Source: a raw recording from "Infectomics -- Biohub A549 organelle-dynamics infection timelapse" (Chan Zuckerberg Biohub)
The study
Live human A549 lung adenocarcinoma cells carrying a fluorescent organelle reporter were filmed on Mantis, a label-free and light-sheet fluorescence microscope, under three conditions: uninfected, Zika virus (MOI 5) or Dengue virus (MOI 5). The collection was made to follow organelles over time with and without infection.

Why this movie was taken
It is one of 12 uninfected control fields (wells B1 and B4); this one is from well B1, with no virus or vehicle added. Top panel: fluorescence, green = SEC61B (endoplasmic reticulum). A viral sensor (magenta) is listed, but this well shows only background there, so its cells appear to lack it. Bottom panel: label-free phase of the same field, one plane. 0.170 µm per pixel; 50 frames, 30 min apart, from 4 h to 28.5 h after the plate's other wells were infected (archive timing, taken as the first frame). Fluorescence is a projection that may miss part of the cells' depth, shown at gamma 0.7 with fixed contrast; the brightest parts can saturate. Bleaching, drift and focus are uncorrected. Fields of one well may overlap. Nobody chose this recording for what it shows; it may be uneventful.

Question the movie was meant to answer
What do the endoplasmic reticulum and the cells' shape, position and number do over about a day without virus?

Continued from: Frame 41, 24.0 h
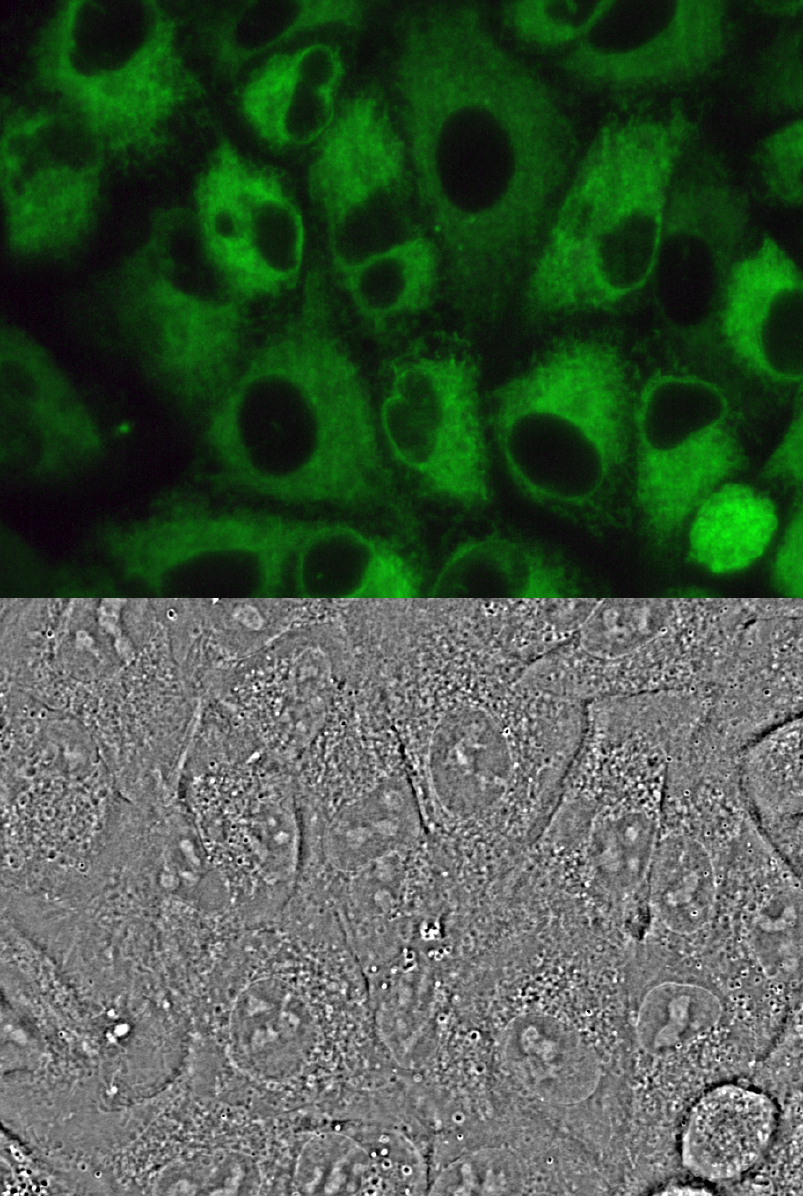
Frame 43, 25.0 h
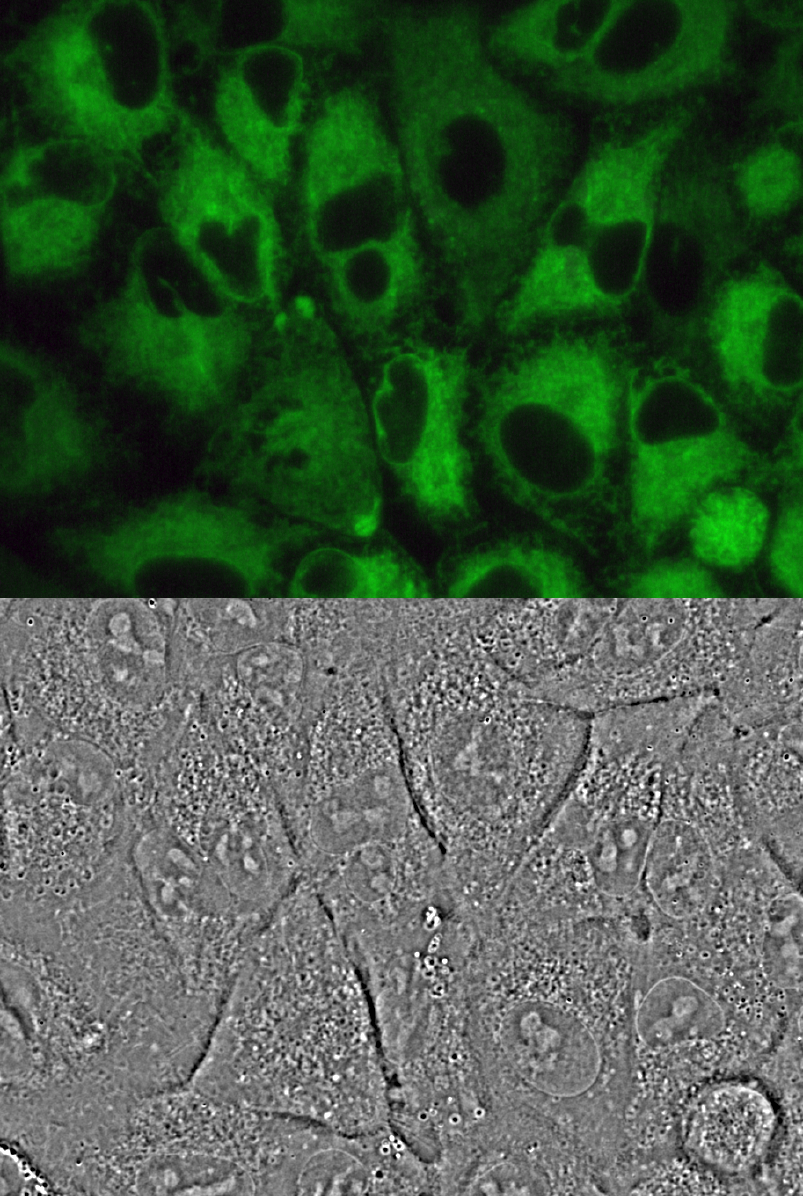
A large cell below the recent daughters, now triangular in outline, has entered mitosis; it is not the triangular cell beside the early gap, which is still in interphase. At 24.5 h its nucleus was still rimmed by SEC61B-labelled ER, with nucleoli in phase; by 25.0 h both are gone, and ER runs in strands between ragged dark pockets, probably unaligned condensed chromosomes. This fits prometaphase, with CDK1 having opened the envelope within 30 min or less. The cell has also pulled in its sides to steep, straight borders but keeps pointed corners, with dense ER knots at the tips. Actomyosin tension has probably begun rounding it while adhesions hold the corners, and the knots may be ER caught in retracting cytoplasm.

In the lower of the recent daughters, the separate hole is replaced by a notched, then heart-shaped nucleus. A lobe joined out of plane now looks likelier than the micronucleus I considered. Its sister's two-lobed nucleus now reads as a single wedge.

The right-margin halo faded without visible chromosomes, so mitosis there is unproven. The compact cell stays round.

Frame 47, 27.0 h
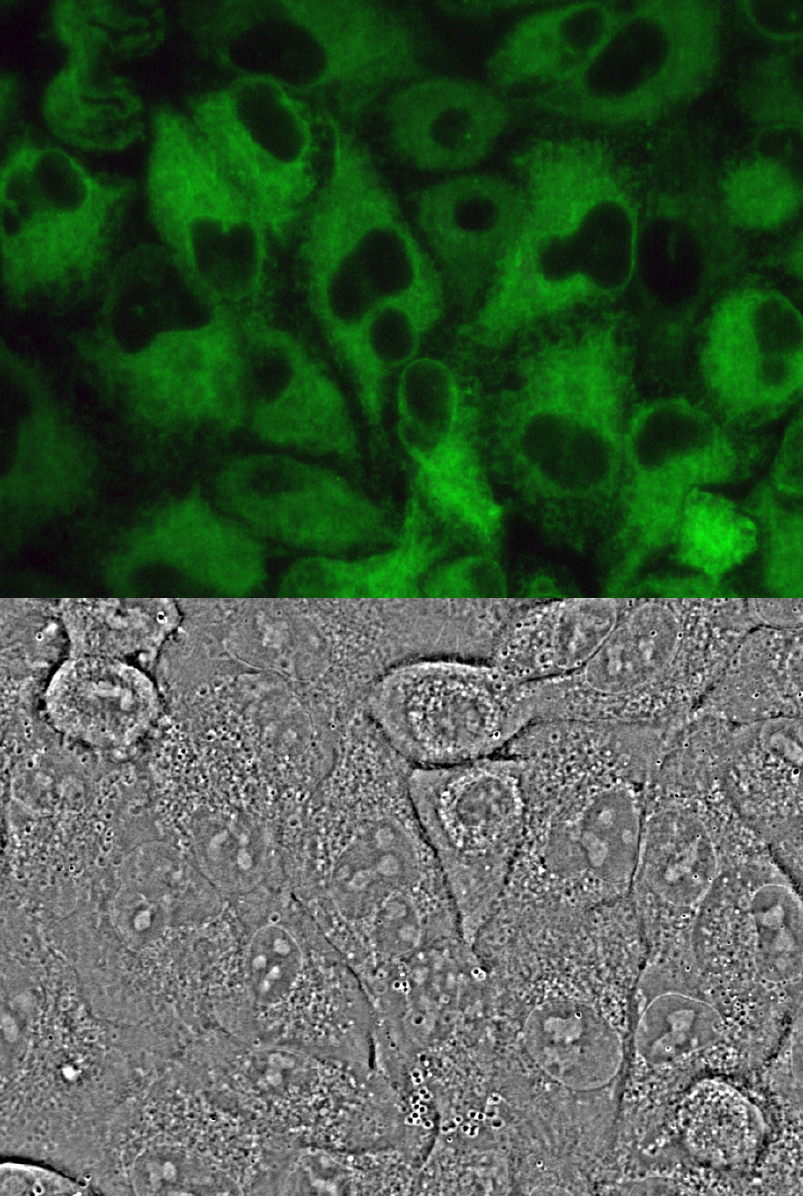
Two neighbouring cells divided in quick succession, and a third probably did. The large cell below the recent daughters, in prometaphase at 25.0 h, had a deep cleft and two rounded daughters by 25.5 h. They flattened by 26.0 h, and phase shows nucleoli in both by 27.0 h, consistent with nuclear rebuilding and renewed rRNA synthesis.

The large cell above the former gap, triangular in the first hours, followed. Phase shows a chromosome plate at 25.5 h, then two separate chromatin bands in an oval, slightly waisted cell at 26.0 h: anaphase with furrowing beginning. SEC61B is excluded from a long pocket spanning the bands, so ER is probably kept out of the spindle midzone as well as the chromosomes. Two daughters stood apart by 26.5 h; by 27.0 h small nuclei are ringed by ER and both cells have pointed, spreading edges.

At the lower margin, a cell with a spread nucleus at 25.5 h was a smooth dome with retraction fibres at 26.0 h; by 27.0 h two flattened ER areas with small dark profiles lie there, so it probably divided with its furrow out of view. At the upper left margin, another cell is now two rounded lobes, probably late cytokinesis; no rounding was evident at 26.5 h.

The compact cell has become angular and ragged, from either renewed spreading or blebbing. The blurred ER at 26.5 h was lost focus.

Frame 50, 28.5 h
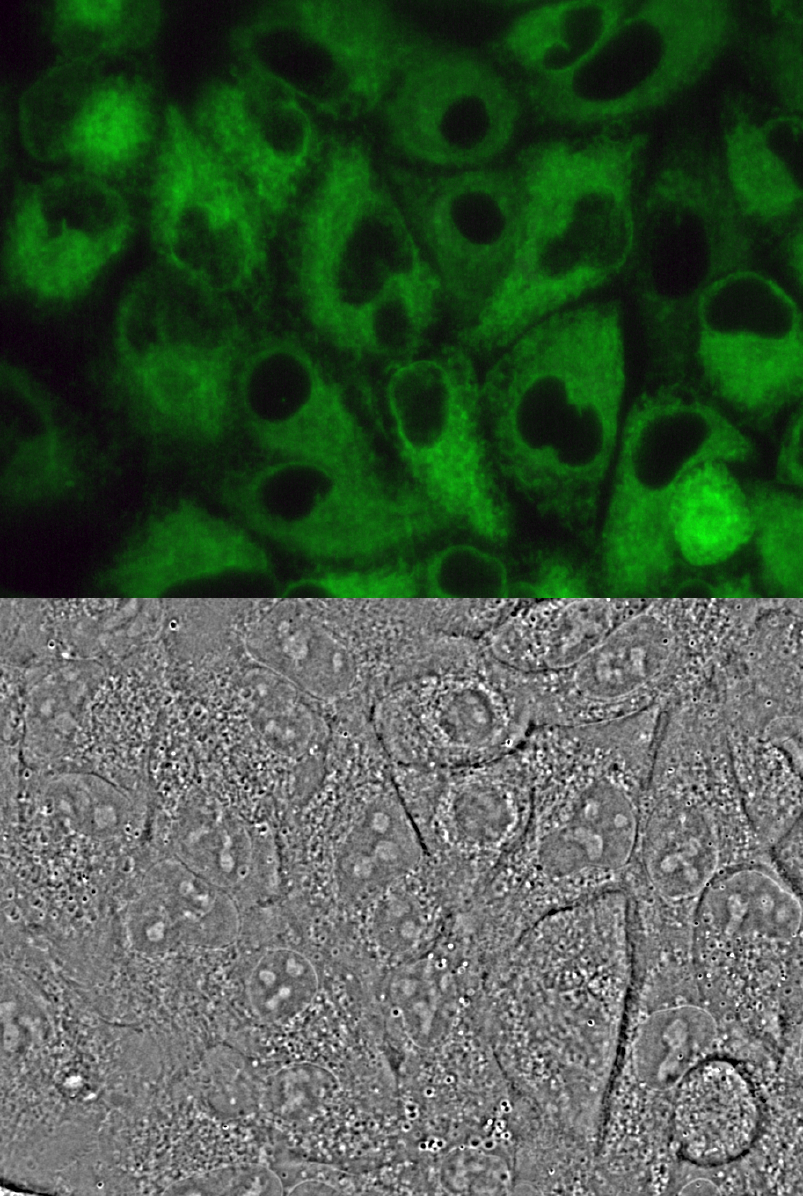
The large cell to the left of the compact cell's immediate neighbour is entering mitosis. Its nucleus was a smooth oval with nucleoli through 28.0 h; by 28.5 h phase shows neither outline nor nucleoli, ER notches into the dark area from two sides, and the flanks have pulled in to steep borders. Early prometaphase fits, with CDK1 opening the envelope and actomyosin tension beginning to round the cell.

The upper-left cell did divide: its daughters had flattened by 27.5 h, with nucleoli by 28.0 h. The two daughters above the gap have larger, smooth round nuclei, consistent with import-driven swelling, and fading halos.

The compact cell became smooth and rounded again, so its ragged edge at 27.0 h was more likely blebbing than spreading; it never visibly divided or broke up. No nuclear profile has been visible in it since 23.5 h, in ER or phase, so whether it is still healthy is unclear.

Over the day, this uninfected field completed eight visible divisions, with two more probable at its edges, and no clear death. ER reorganised strongly only around mitosis and cell movement, then regained its interphase form. Migrating cells had covered the open substrate by about 6 h, so division packed a sheet that was already closed.

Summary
These A549 cells use one continuous ER, marked by the translocon subunit SEC61B, that surrounds the nucleus and extends as a network toward the cell margins. Spreading and migrating cells covered nearly all of the central gap by about 6.0 h, before any division; division then packed an already closed sheet. In moving cells, ER followed the advancing front and withdrew from the rear.

Eight visible divisions followed, from about 10 to 28 h, with three between 25.5 and 27.5 h. Two more are probable at the field edges (left margin 16.5–18.0 h, lower margin 26.0–27.0 h), and another cell was probably in early prometaphase at 28.5 h. In the best-resolved mitoses the nuclear outline disappeared, ER was excluded from the chromosomes, and the cell contracted and split. Daughters regained ER-rimmed nuclei and flattened within about 1–2 h. CDK1 activity and actomyosin tension, known drivers elsewhere, probably underlie this sequence. One compact cell neither divided nor visibly broke up.

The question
Partly answered. Without virus, interphase ER kept its perinuclear mass and peripheral network, reorganising mainly with migration and mitosis (metaphase at 14.0 h, rebuilt nuclei at 15.5 h, anaphase at 26.0 h). Cells spread and moved early (4.0–9.0 h), then rounded and respread around divisions. Visible nuclei rose from roughly 16 to about 27, though cells crossing the field edges make this approximate, and no death was clear. The cytoplasm also grew more granular, with local phase contrast up about 30%, and by a similar 20–30% in two other control fields; crowding, thicker cells or accumulating vesicles could explain it. The movie cannot measure ER amount or fine remodelling: focus shifts at 7.0, 16.5–17.0 and 21.5–23.5 h removed peripheral ER, those at 12.5 and 26.5 h blurred it, and reporter signal fell by about 20–30% in this and the two other control fields, as bleaching would cause. It is one control field, with no infected comparison.

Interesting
1. Daughter nuclei of the strongly labelled cell were deeply indented, with ER massed away from the division site (15.5 h); the upper one was still lobed at 28.5 h, 14 h after division. Centrosome or ER pressure, or reassembly on a curved chromatin disc, could cause it; in other cells, mislocalised microtubules at telophase give lobulated nuclei (PMC4350100). The shape is clear, the cause a guess. Test with centrosome and lamin markers and brief nocodazole.

2. The compact cell drew in its corners by 18.0 h, became spherical and blebbed transiently, yet persisted with dense ER. Its nucleus was not visible from 24.0 h on, hidden by ER or altered. Poor adhesion, crowding by neighbours, slow stress or slow death are possible; I am confident of the shape change only. Test with a caspase reporter, a viability dye, paxillin and an ER-stress reporter.

3. The central cell with two nuclear profiles appears to persist from 4.0 to 28.5 h without dividing while neighbours divided. A549 cells have wild-type p53 (PMC7246764), so arrest after failed cytokinesis is possible, but failed cytokinesis alone did not arrest primary fibroblasts (PMC554097), a day is about one cycle, and the profiles may be one lobed nucleus. Confidence in arrest is low. Test with three-dimensional imaging, DNA content, FUCCI and p21 staining.

